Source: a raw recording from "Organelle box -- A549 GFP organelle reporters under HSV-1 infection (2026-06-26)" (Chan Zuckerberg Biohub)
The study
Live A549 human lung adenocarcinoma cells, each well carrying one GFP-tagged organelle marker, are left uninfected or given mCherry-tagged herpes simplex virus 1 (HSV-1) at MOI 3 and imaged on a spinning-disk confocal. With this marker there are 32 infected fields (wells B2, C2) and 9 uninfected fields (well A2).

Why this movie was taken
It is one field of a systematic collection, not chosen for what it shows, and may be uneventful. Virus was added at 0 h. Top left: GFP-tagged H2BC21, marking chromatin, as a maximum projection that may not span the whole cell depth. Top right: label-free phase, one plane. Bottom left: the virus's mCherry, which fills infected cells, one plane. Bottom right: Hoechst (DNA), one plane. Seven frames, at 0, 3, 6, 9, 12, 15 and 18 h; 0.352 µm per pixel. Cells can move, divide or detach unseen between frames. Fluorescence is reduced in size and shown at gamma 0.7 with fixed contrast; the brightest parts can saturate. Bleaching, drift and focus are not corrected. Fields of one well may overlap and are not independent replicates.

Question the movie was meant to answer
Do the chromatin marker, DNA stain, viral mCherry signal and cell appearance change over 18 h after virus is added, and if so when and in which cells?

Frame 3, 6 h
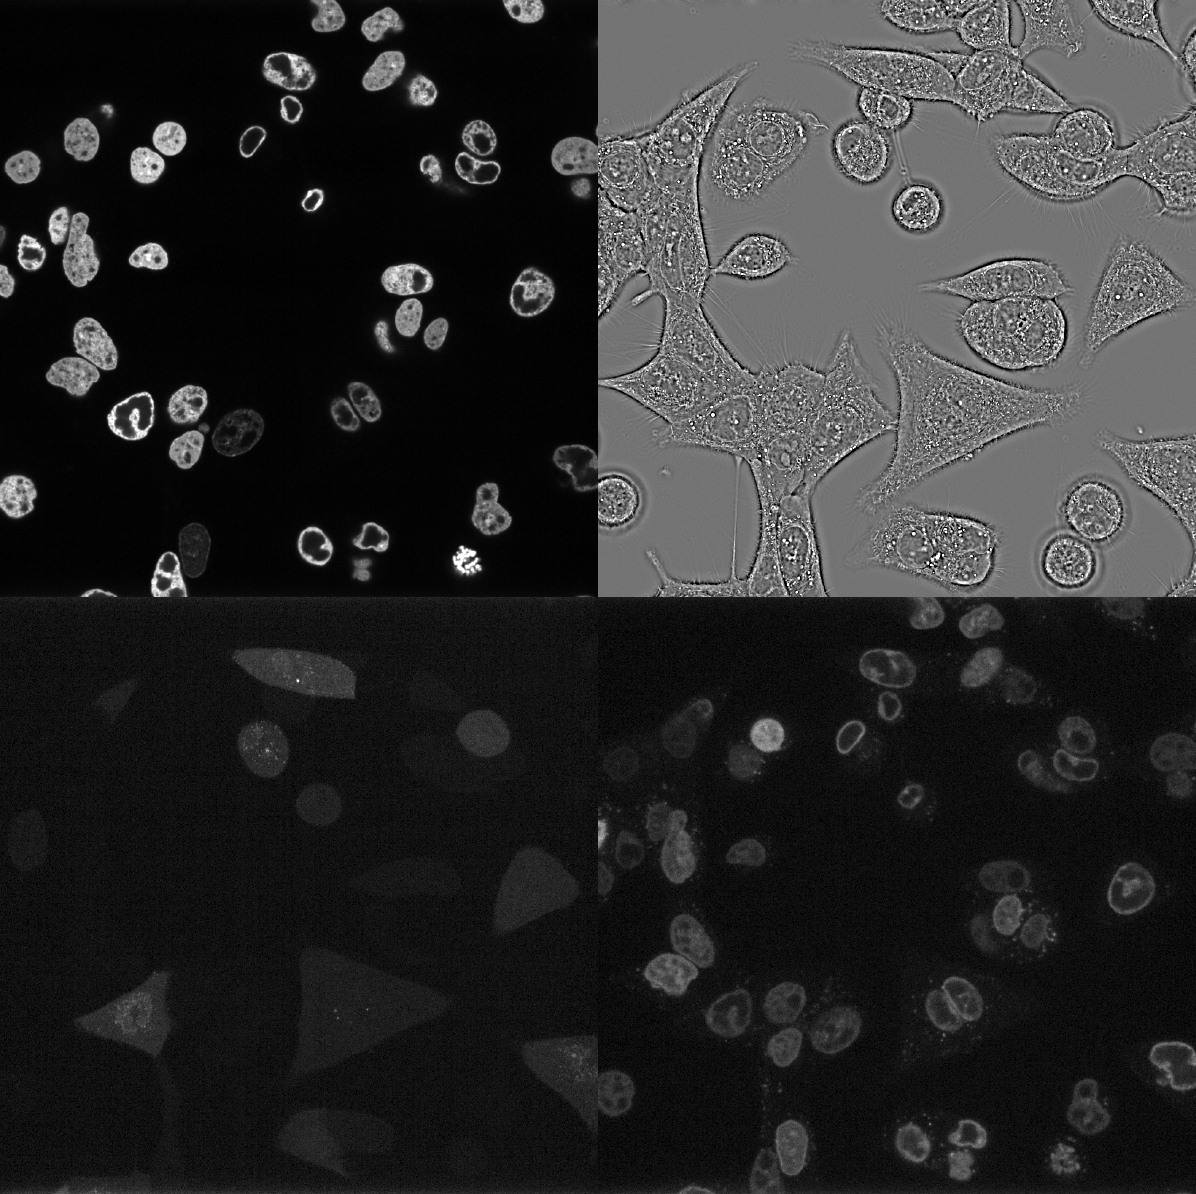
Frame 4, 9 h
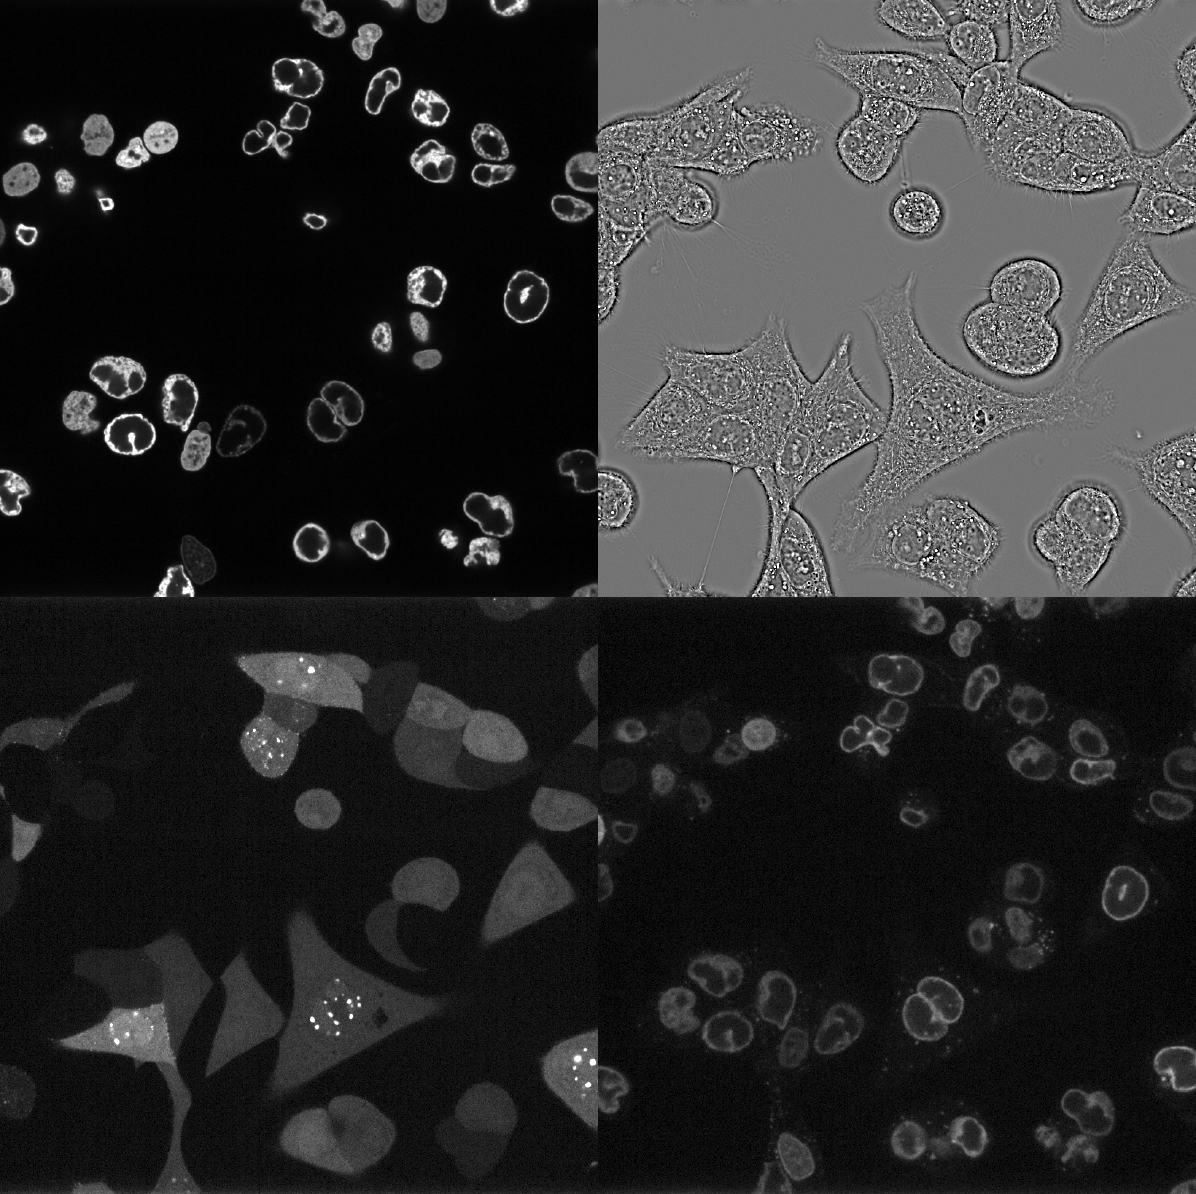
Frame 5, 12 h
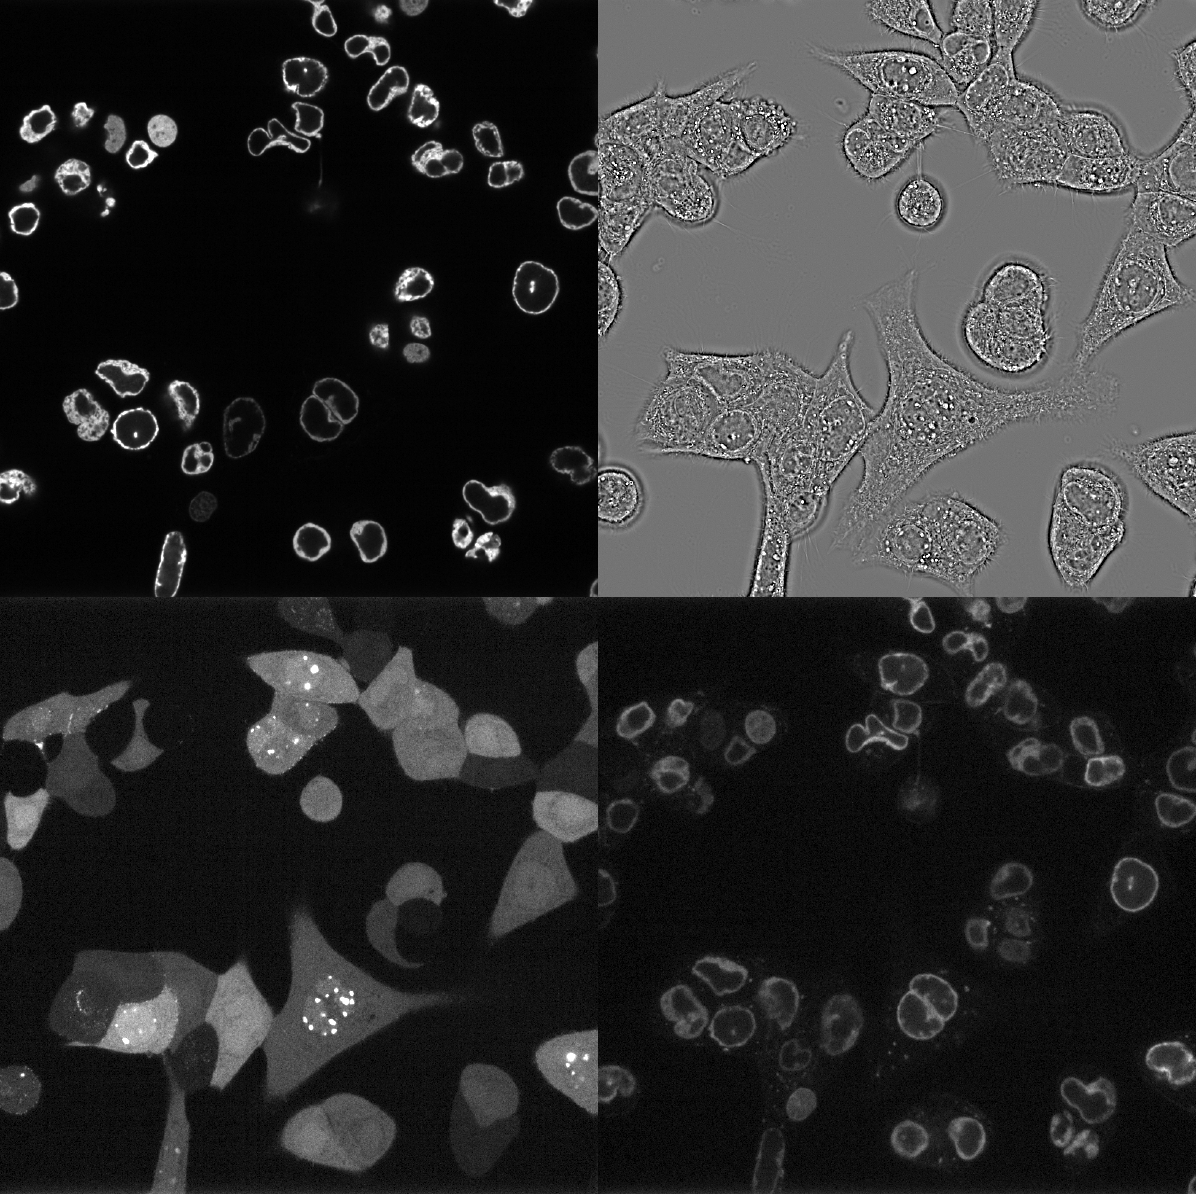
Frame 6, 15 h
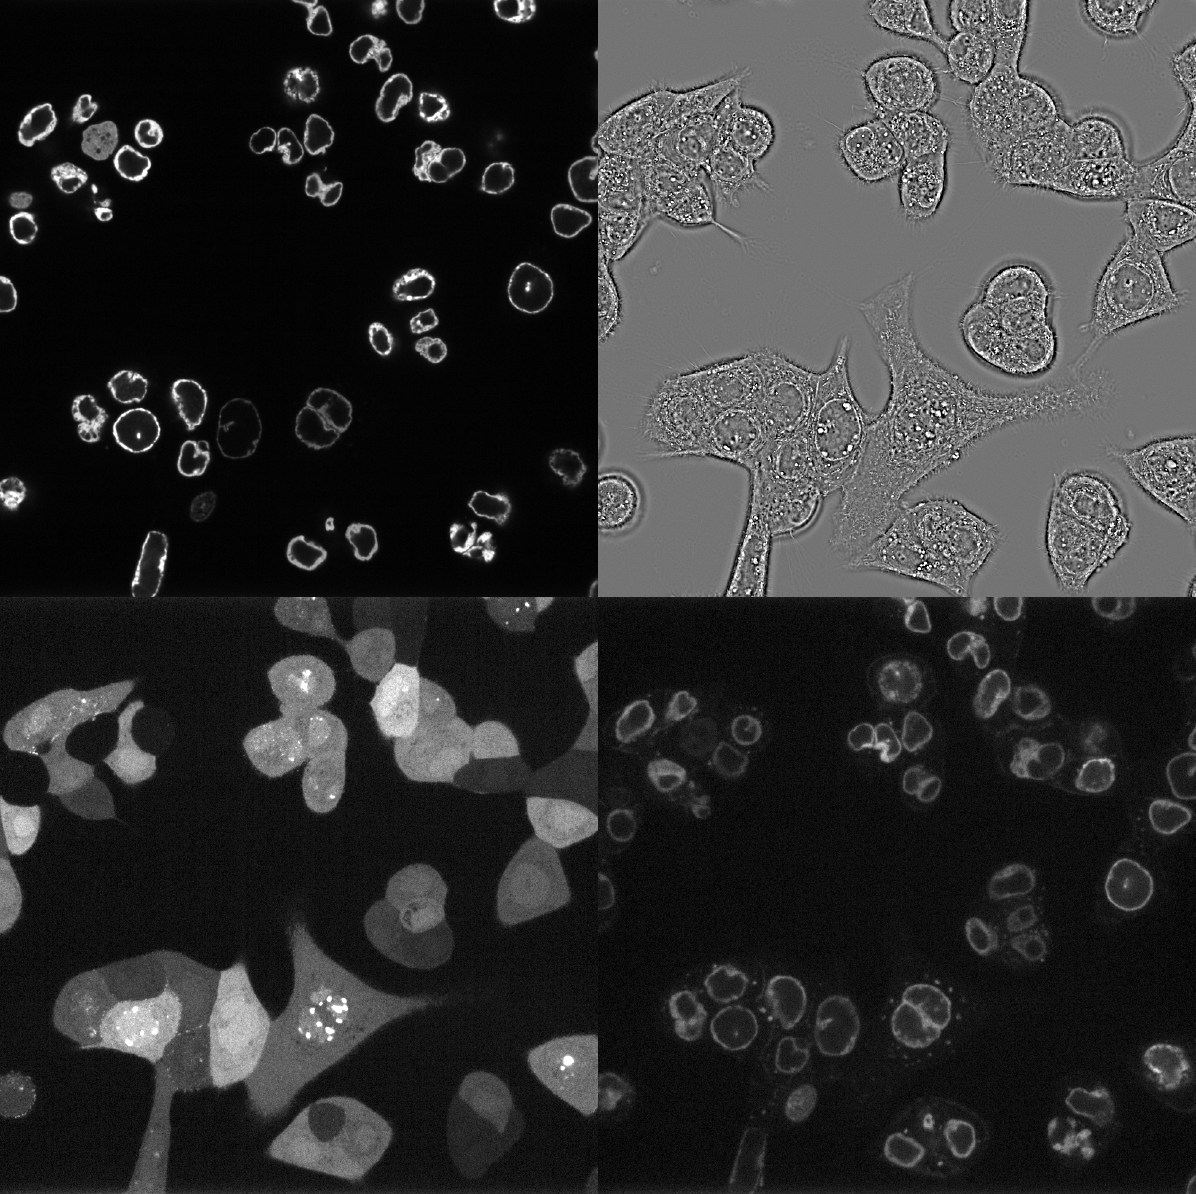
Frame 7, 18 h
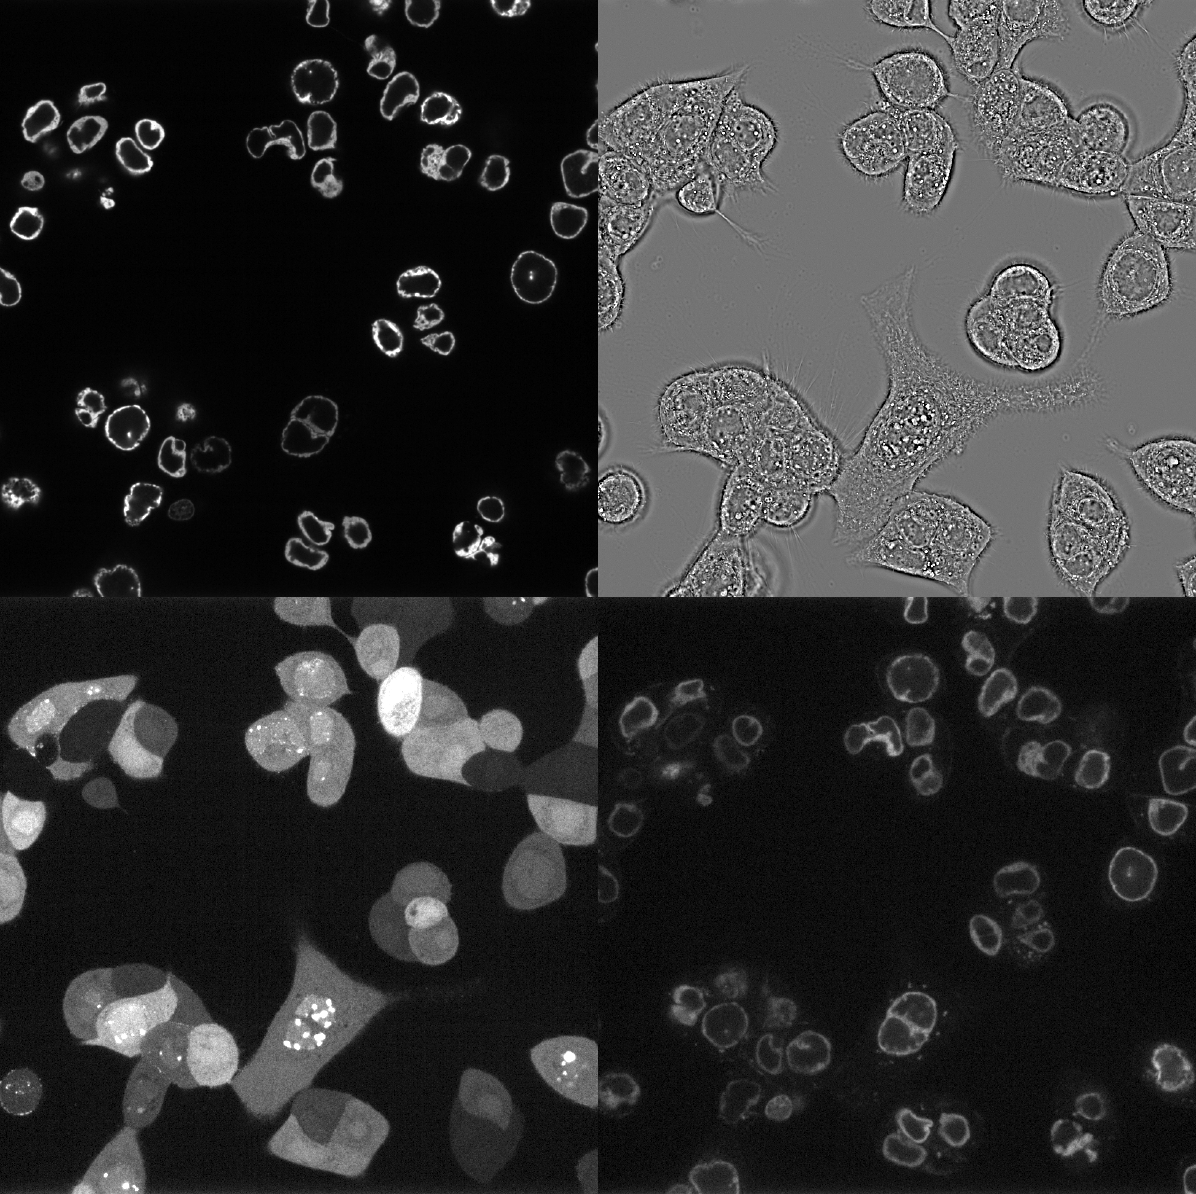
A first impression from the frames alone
Nuclear mCherry foci grow independently of how bright the cell is. Seen: the binucleate cell has tiny dots over its nuclei at 6 h. They become many bright foci by 9 h and cover more area up to 18 h (about 14 to 59 µm² in the notes), while its diffuse mCherry stays moderate. The cell beside it reaches higher diffuse mCherry at 12-15 h but remains almost smooth. Foci therefore do not simply track bulk reporter concentration. Inference: a separate step, such as a late protein scaffold, capsid or tegument assembly, or a nuclear condensate, may recruit the reporter. Aggregation that depends on cell state is an alternative. Whether the mCherry is free or fused to a viral protein is not stated.

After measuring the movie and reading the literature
Viral glow clumps in only some nuclei
In four filmed fields of cells infected with red-tagged herpes virus, about a third of red nuclei (49 of 144 at 18 h) carry red clumps while many equally red or redder ones stay smooth; this looks like the known clumping of tagged viral capsid protein, although the record does not say what the red tag is attached to.

What could not be tested comes first: the construct, staining, and full depth. The cause of the foci is therefore inference.

A549 cells infected with mCherry-tagged HSV-1 become red between 6 and 9 h. The first reader saw bright foci in one binucleate cell and none in a redder neighbour. That is correct. The cell has 4 dim foci at 6 h and 12-17 from 9 h, all within its nuclei; their number then holds while their area grows (43 to 99 µm²; 51 to 82 with another cut). The reader's 14-59 µm² was not reproduced. The neighbour is equally red at 9 h and 1.6-1.9 times redder at 12-15 h, without foci.

The foci are physical bodies in this cell: phase is brighter at them than at all shifted positions from 9 h, while GFP and Hoechst are not raised. Across fields the phase excess was significant in only 2 of 4. Uninfected fields (2 of 2) and 0-3 h frames have no foci. All 3 other infected fields, from both wells, show the same mixture.

Of 144 red nuclei at 18 h, 49 carry foci; of the brightest quarter, 22 of 36 are smooth. The rank correlation is 0.08-0.20 with a relative cut. Against this, the dimmest quarter has few foci early (3 of 19 at 9 h), stricter cuts give 0.2-0.3 at 9-12 h, and a flat cut gives 0.47-0.71, which I attribute to noise in bright cells. 'Weakly coupled between cells' is fair; 'independent' is too strong, and within the binucleate cell foci and diffuse signal rise together.

mCherry is one plane, not a projection, so some smooth nuclei could hide foci. Restricting to nuclei in plane by Hoechst left 67 of 122 smooth at 18 h and did not raise the correlation. The nuclear mask uses the GFP projection, so 'nuclear' means over the nucleus. Gamma was undone; saturation limits focus size and brightness. Averaging did not create the foci.

The likely biology is ordinary. Fluorescent tags on VP26 are known to form nuclear aggregates in a fraction of cells from about 6 h (PMC3432071; PMC5977239). The record does not name the construct and says mCherry fills cells, which fits a purely capsid-bound tag poorly. Another fusion, nuclear size or stage (nuclei with foci are larger at 12 and 15 h) or a mixed stock remain possible.

What is left as new is the live nucleus-by-nucleus comparison, in 4 fields.

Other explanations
1. Free mCherry clumping where concentrated (about 10%). Against: 9/19 to 22/36 of the brightest-quarter nuclei are smooth; strong foci are nuclear. For: few foci in the dimmest quarter early (3/19, 5/29); weak early correlation at stricter cuts; no construct information.

2. Fusion to another viral protein (tegument, ICP4, ICP8) marking replication compartments or condensates (about 15%). For: PMC6570482 reports ICP4 going from diffuse to foci. Against: the foci stay compact and are phase-bright in the binucleate cell, and do not grow to fill the nucleus.

3. Foci outside the single mCherry plane. Tested as far as possible: keeping only nuclei whose Hoechst plane matches the GFP projection (correlation > 0.7), 36/69, 52/102, 62/119 and 67/122 are still smooth and rho stays 0.05-0.16. This lowers the rival but cannot exclude it without z-stacks.

4. Nuclear size, cell state or infection stage. Nuclei with foci are larger (187 vs 148 µm² at 9 h, p 0.03; 197 vs 162 at 12 h, p 0.002). Dropping merged or edge nuclei, size still differs at 12 h (220 vs 165, p 0.004) and 15 h (202 vs 151, p 0.014) but not at 9 h (p 0.13) or 18 h (p 0.21). Part of the effect may come from this; a larger nucleus also gives more area to hold foci.

5. Mixed virus stock. Untested. PMC5977239 notes reversion of some constructs to non-fluorescent virus, which would give dark cells, not smooth red ones.

6. Saturation, bleed-through, noise: rejected as the source of the foci by controls and by GFP and Hoechst not being raised; saturation does affect their measured size.

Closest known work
Nearest: PMC3432071 (opened in passages), Nagel et al. 2012: HSV-1 with fluorescent VP26 forms nuclear aggregates. With a GFP-VP26 virus 25% of nuclei had them at 6 h and 70% at 10 h; they hold VP5, VP26, pUL17 and pUL25, are electron-dense, often lack capsids, and depend on tag, cell line and stage of infection. Same: nuclear foci, onset, only some cells, density. Differs: mainly fixed Vero, RPE and HeLa cells, known constructs, MOI 10; mRFP tag aggregated least. Left as new: a live comparison in A549 cells of foci against diffuse signal nucleus by nucleus, not seen in the passages read.

PMC5977239 (opened in passages): aggregates are a persistent problem of VP26 tags; monomeric tags reduce but do not remove them; its HSV-2 mNeonGreen fusion had none.

PMC6570482 (opened in passages): live HSV-1 cells with ICP4 going from diffuse to foci, large cell-to-cell differences; there, foci follow level and stage.

PMC12204162 (opened, passages only): other HSV-1 nuclear aggregates (VICE domains); no match to this reporter in the passages.

PMC8123221 (not opened, abstract only): ICP4 condensates that are dose- and time-dependent.

Ward et al. 1996 (assemblons) was seen only as cited in PMC3432071.

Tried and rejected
A flat low threshold gave rho 0.47-0.71. I set it aside because it scores noise in bright cells (the smooth neighbour got 21 µm² at 15 h), but the relative cut could bias the other way by demanding brighter foci in brighter cells, so the true link lies between; the in-plane strong-focus measure gives 0.31, 0.27, 0.16, 0.14, the first two significant (p 0.009, 0.007).

Counting all spots above a low cut gave no nuclear enrichment (33-61 in 100 spots nuclear, near the area share); only strong foci are nuclear.

Phase at foci across fields was significant in 2 of 4, so that claim is kept for the binucleate cell only.

The first segmentation missed the dim-GFP smooth neighbour; a lower cut recovered it. A few spots at 0-3 h in a check were not found by the stricter measure.

Cells were not tracked across the population, so whether smooth cells clump later is not measured.

